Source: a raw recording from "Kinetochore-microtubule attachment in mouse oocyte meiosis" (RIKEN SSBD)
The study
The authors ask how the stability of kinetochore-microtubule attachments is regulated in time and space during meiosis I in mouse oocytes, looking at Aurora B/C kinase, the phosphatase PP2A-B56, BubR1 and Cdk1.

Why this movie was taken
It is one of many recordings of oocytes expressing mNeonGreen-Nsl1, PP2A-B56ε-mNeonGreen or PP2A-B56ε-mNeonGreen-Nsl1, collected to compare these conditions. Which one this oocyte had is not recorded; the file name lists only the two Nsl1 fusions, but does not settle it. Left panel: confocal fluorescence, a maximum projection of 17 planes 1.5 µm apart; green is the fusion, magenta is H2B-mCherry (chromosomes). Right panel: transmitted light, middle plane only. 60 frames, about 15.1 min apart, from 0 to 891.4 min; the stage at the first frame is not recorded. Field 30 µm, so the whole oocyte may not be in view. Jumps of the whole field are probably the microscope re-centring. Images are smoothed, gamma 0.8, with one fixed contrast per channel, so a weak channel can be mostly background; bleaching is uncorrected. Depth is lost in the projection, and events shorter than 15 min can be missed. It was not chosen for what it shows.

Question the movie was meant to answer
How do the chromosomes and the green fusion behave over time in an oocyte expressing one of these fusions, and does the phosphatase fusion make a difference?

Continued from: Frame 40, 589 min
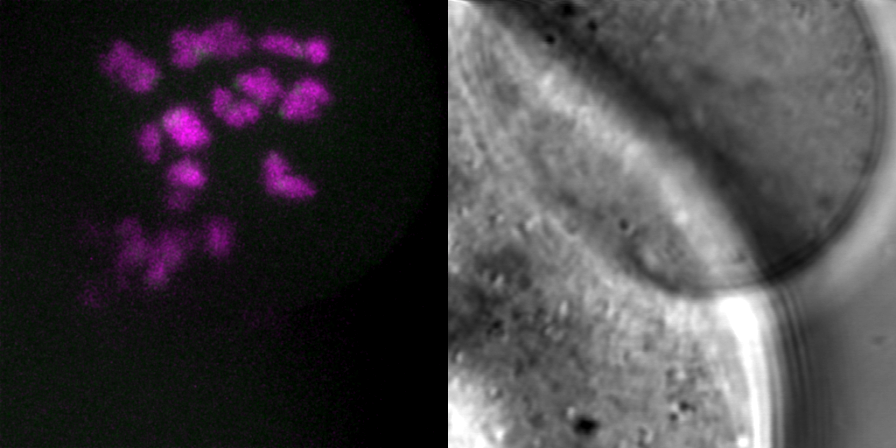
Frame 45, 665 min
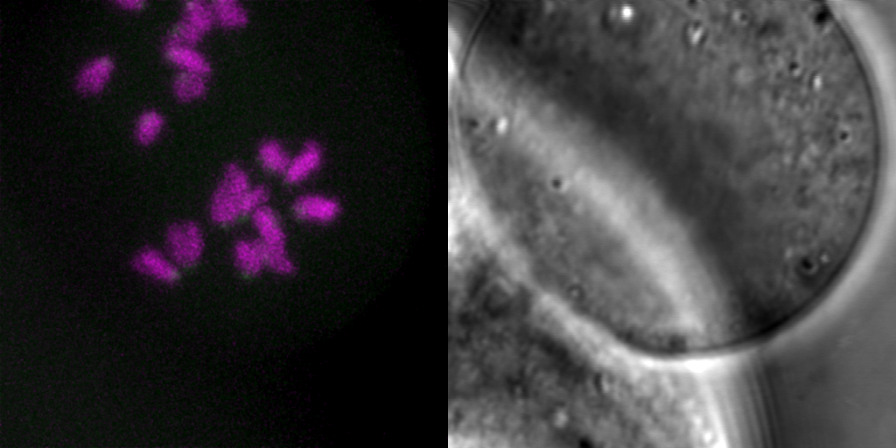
The polar body's chromosomes stay condensed and keep reshuffling, with no plate or nucleus. By 650 min about 18 to 20 bodies lie scattered over some 20 µm; by 665 min they form two loose groups several micrometres apart, with some cut off by the field edge. Because no alignment preceded this gap, it is probably disorganised microtubule forces or cell turning, not anaphase II.

The dim group reappears compact at 619 min, loosens into a dozen or so bodies at 635 min, grading into the brighter set, and almost vanishes at 650 min while the bright bodies become more numerous. One set tumbling through depth could look like this at 635 min. However, total chromatin signal at 574 min was about 40% higher than at 650 min, and the lowest bodies at 635 min lie beyond the polar body's mid-plane outline, so a second set, the egg's, remains the likelier source of the dim group, without being proven.

The polar body now shows a rounded edge about 28 µm across, apparently overlapping its neighbour. Nearly every dyad carries one or two fusion foci, now easily told from the cytoplasm. They mark centromeres, but cannot test phosphatase effects.

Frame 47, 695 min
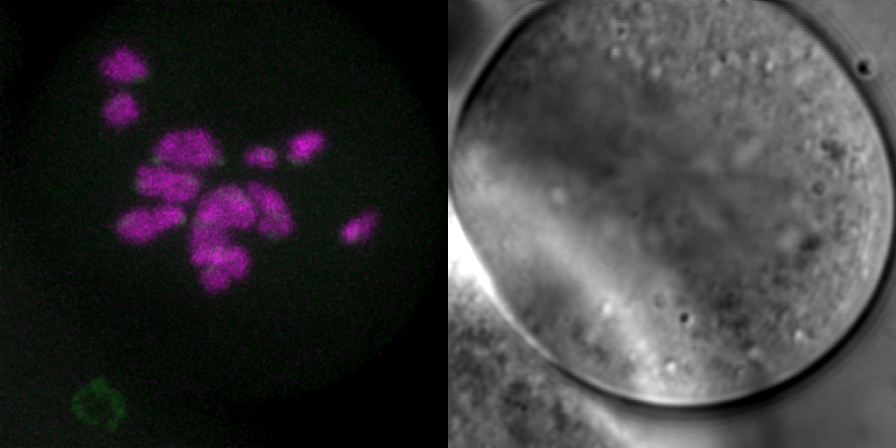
The polar body's chromosomes are still moving without reaching metaphase or anaphase. By 680 min the two groups have dispersed into about 15 separate bodies, several bilobed or V-shaped, over roughly 19 µm. By 695 min most have gathered into a core about 12 by 11 µm, leaving a few outliers. Rapid mixing of the groups supports my view that their gap was not anaphase II. Weak, disorganised microtubule forces probably shift the dyads, with turning of the cell adding to the change. The count at 680 min fits one partly overlapping set of about 20 dyads.

More of the polar body is now in view, a nearly round cell about 29 µm wide, with granules toward one side and the chromosomes in clearer cytoplasm.

A hollow fusion-positive ring about 3.5 µm wide appears over the granular neighbour, just outside the polar body's outline. In other mouse oocytes the midbody remnant stays at the egg's surface beside the polar body [PMC13689505], so this is probably the earlier shell, now smaller and dimmer. Its sudden return may only reflect a change of field or depth. Each dyad carries fusion foci, usually at one end, with no common direction across the set, as expected of kinetochores that are not bioriented. The construct remains unresolved.

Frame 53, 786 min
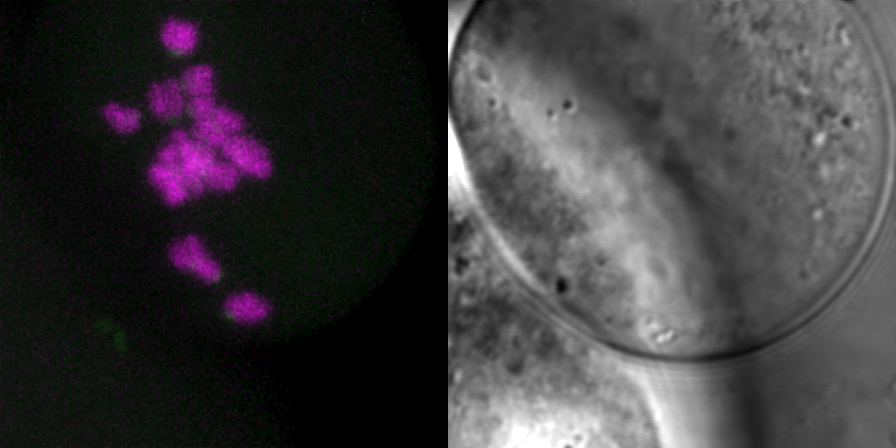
The polar body's dyads keep rearranging without forming a metaphase plate, and they remain condensed about 13 hours into the recording. From the 695 min core they scatter by 710 min, surround an empty centre at 725 min, then line up as a loose column 21 to 24 µm long at 740 and 755 min. That column is not a plate: it is far too long, and its fusion foci do not form two opposed rows, as bioriented sister kinetochores would. By 771 min the bodies lie in a row roughly across its direction, and by 786 min most have regathered into a core, leaving several outliers.

About 18 bodies resolve at 755 min, again close to one set of 20 dyads, with no sign of mass sister separation.

The granule-rich side of the cell hardly shifts meanwhile, so I probably gave whole-cell turning too much weight. Weak, disorganised microtubule forces or cytoplasmic flow are likelier.

The fusion-positive ring recurs in nearly the same place over the neighbour beside the contact, varying in brightness, as a midbody remnant held at the egg's surface would. Foci on most dyads confirm centromere or kinetochore signal, but cannot identify the construct.

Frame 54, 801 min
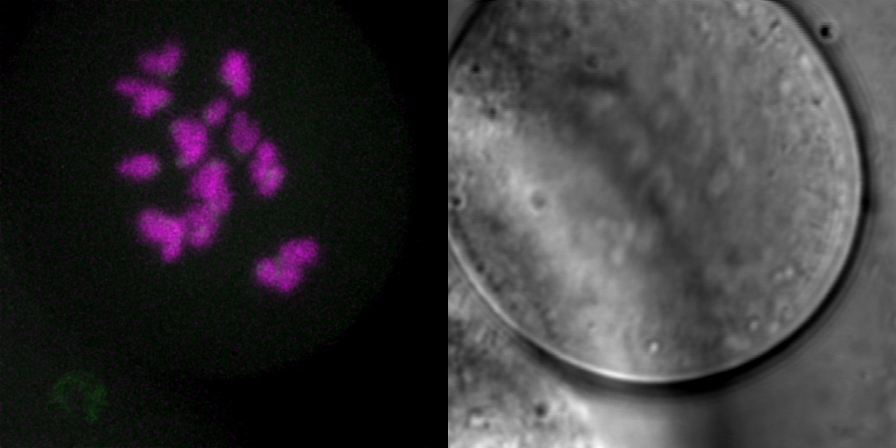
The polar body's dyads have come out of the 786 min core again, so that gathering was another passing arrangement and not the start of a metaphase plate. By 801 min they lie as about 13 separate or overlapping bodies, several bilobed or V-shaped, over roughly 17 by 14 µm. The distant outliers have drawn closer while the core has loosened, so this is mixing more than simple dispersal. Continued condensation suggests Cdk1 activity is still high, while any microtubules present are probably too disorganised to hold the dyads at an equator.

The granules that marked one side of the cell are much less distinct, and its rim looks different, so the imaged plane has changed or the cell has turned. Turning, which I had discounted, may therefore contribute here.

Fusion foci still mark most dyads near one end, facing in different directions, so centromeres keep the fusion hours after division without being lined up. The hollow ring, about 3.5 µm wide, remains over the neighbour beside the cell contact, away from the chromosomes, and is probably the midbody remnant. The construct stays unresolved.

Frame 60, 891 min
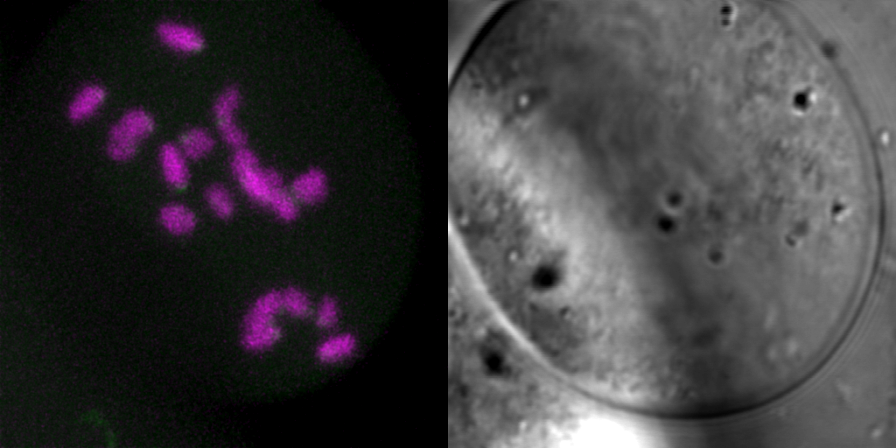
The polar body's dyads end the recording condensed and unaligned, with no nucleus, plate or anaphase II. At 816 min they gather within about 16 µm, then split into loose groups by 831 min and string out over more than 20 µm from 846 min. Some bodies leave the field, but at 891 min about 15 remain, including an arc beside one cell edge. That fits one partly overlapping set of 20 dyads, without mass sister separation.

Faint transmitted-light streaks in the clear cytoplasm, best seen at 861 min, run roughly along this scatter. I may therefore have overstated microtubule disorganisation: a loose, elongated array could move dyads without holding them at an equator, although microtubules are unlabelled. The arc's fusion foci lie mainly on its inner side, as if its centromeres faced a common centre, which would fit a small local focus of microtubules.

Fusion foci persist on most dyads to the end, so the fusion stays at centromeres or kinetochores. The probable midbody remnant over the neighbour is now only partly in view. This oocyte alone, with its construct unresolved, cannot show whether the phosphatase fusion altered attachment.

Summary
Meiosis I separates homologous chromosomes: microtubules pull paired kinetochores toward opposite poles, Aurora B/C loosens attachments, PP2A-B56 stabilises them, and separase finally cuts arm cohesin. None of these was labelled here, except possibly B56. The oocyte began with an intact nucleus, which broke down within 15 min, and bivalents became mostly distinct by 60 to 76 min. They shared an axis by about 181 to 242 min, implying a bipolar spindle, and crowded into a rough band at 287 min. That band had loosened by 302 min, and no compact plate was seen. Homologues came apart between 347 and 363 min. One set formed a ring at 393 min, and division looked nearly or fully complete by 408 min, probably producing an oversized first polar body. From 423 to 891 min its dyads stayed condensed and kept rearranging, without forming a nucleus, a plate or a recognisable anaphase II. A dim second group at 514 to 635 min was probably the egg's set, but this was not proven.

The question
The movie answers this partly for chromosome and fusion behaviour and not at all for the phosphatase effect. Chromosomes went from scattered bivalents to a shared axis (242 min), incomplete alignment (287 to 317 min), segregation (363 min) and a prolonged dispersed state (423 to 891 min). The fusion, undetectable at 0 min, appeared as very faint foci by about 91 to 121 min. By 166 to 212 min weak but distinct foci marked the tips of most bivalents, often both ends, and they persisted at the centromeric ends of dyads to the end. Signal over chromosome bodies also rose before anaphase. A much brighter structure, probably the midzone and then the midbody, appeared at 378 min. Kinetochore foci could come from Nsl1 or from recruited B56, so the construct stays unidentified. Anaphase without a settled plate could fit premature stabilisation, but one oocyte with unlabelled microtubules and no comparison of known construct cannot show it.

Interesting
1. The polar body seems oversized, about 26 to 29 µm across (408, 438 and 695 min). The chromosomes' centre stayed about 15 µm from the cell edge from 257 to 363 min, so anaphase before the spindle fully reached the cortex is possible. I am fairly confident of the size, but not the cause. Whole-oocyte imaging with labelled tubulin and actin would test it.

2. Anaphase began under six hours after nuclear breakdown, without a compact plate, earlier than the 7 to 9 hours reported elsewhere [PMC6168559]. Two other recordings of this set took about 5.5 and 6.2 hours, and a third had not divided by 891 min, so strain or handling may matter as much as construct. Compare sibling controls of known construct for Mad2 loss, securin destruction and cold-stable microtubules, with and without B56ε fusion.

3. A bright fusion-positive body formed behind the segregating set (378 min), became a wedge at the cleft (393 min), a shell with threads (423 to 499 min), and probably the ring beside the egg (695 to 891 min). A similar bar and shell arose in another same-day oocyte. Midbody is likely, but unproven; its cause could be B56 binding or the local translation known in meiotic midbodies [PMC10654508]. Co-labelling MKLP1, with free mNeonGreen as control, would test it.

4. The polar body's dyads stayed condensed and mobile for about eight hours, suggesting sustained Cdk1 activity with a spindle unable to align them. Condensation is clear; the mechanism is a guess, and turning adds apparent movement. Labelled tubulin and a Cdk1 sensor, with nocodazole or a Cdk1 inhibitor after extrusion, would separate the causes.

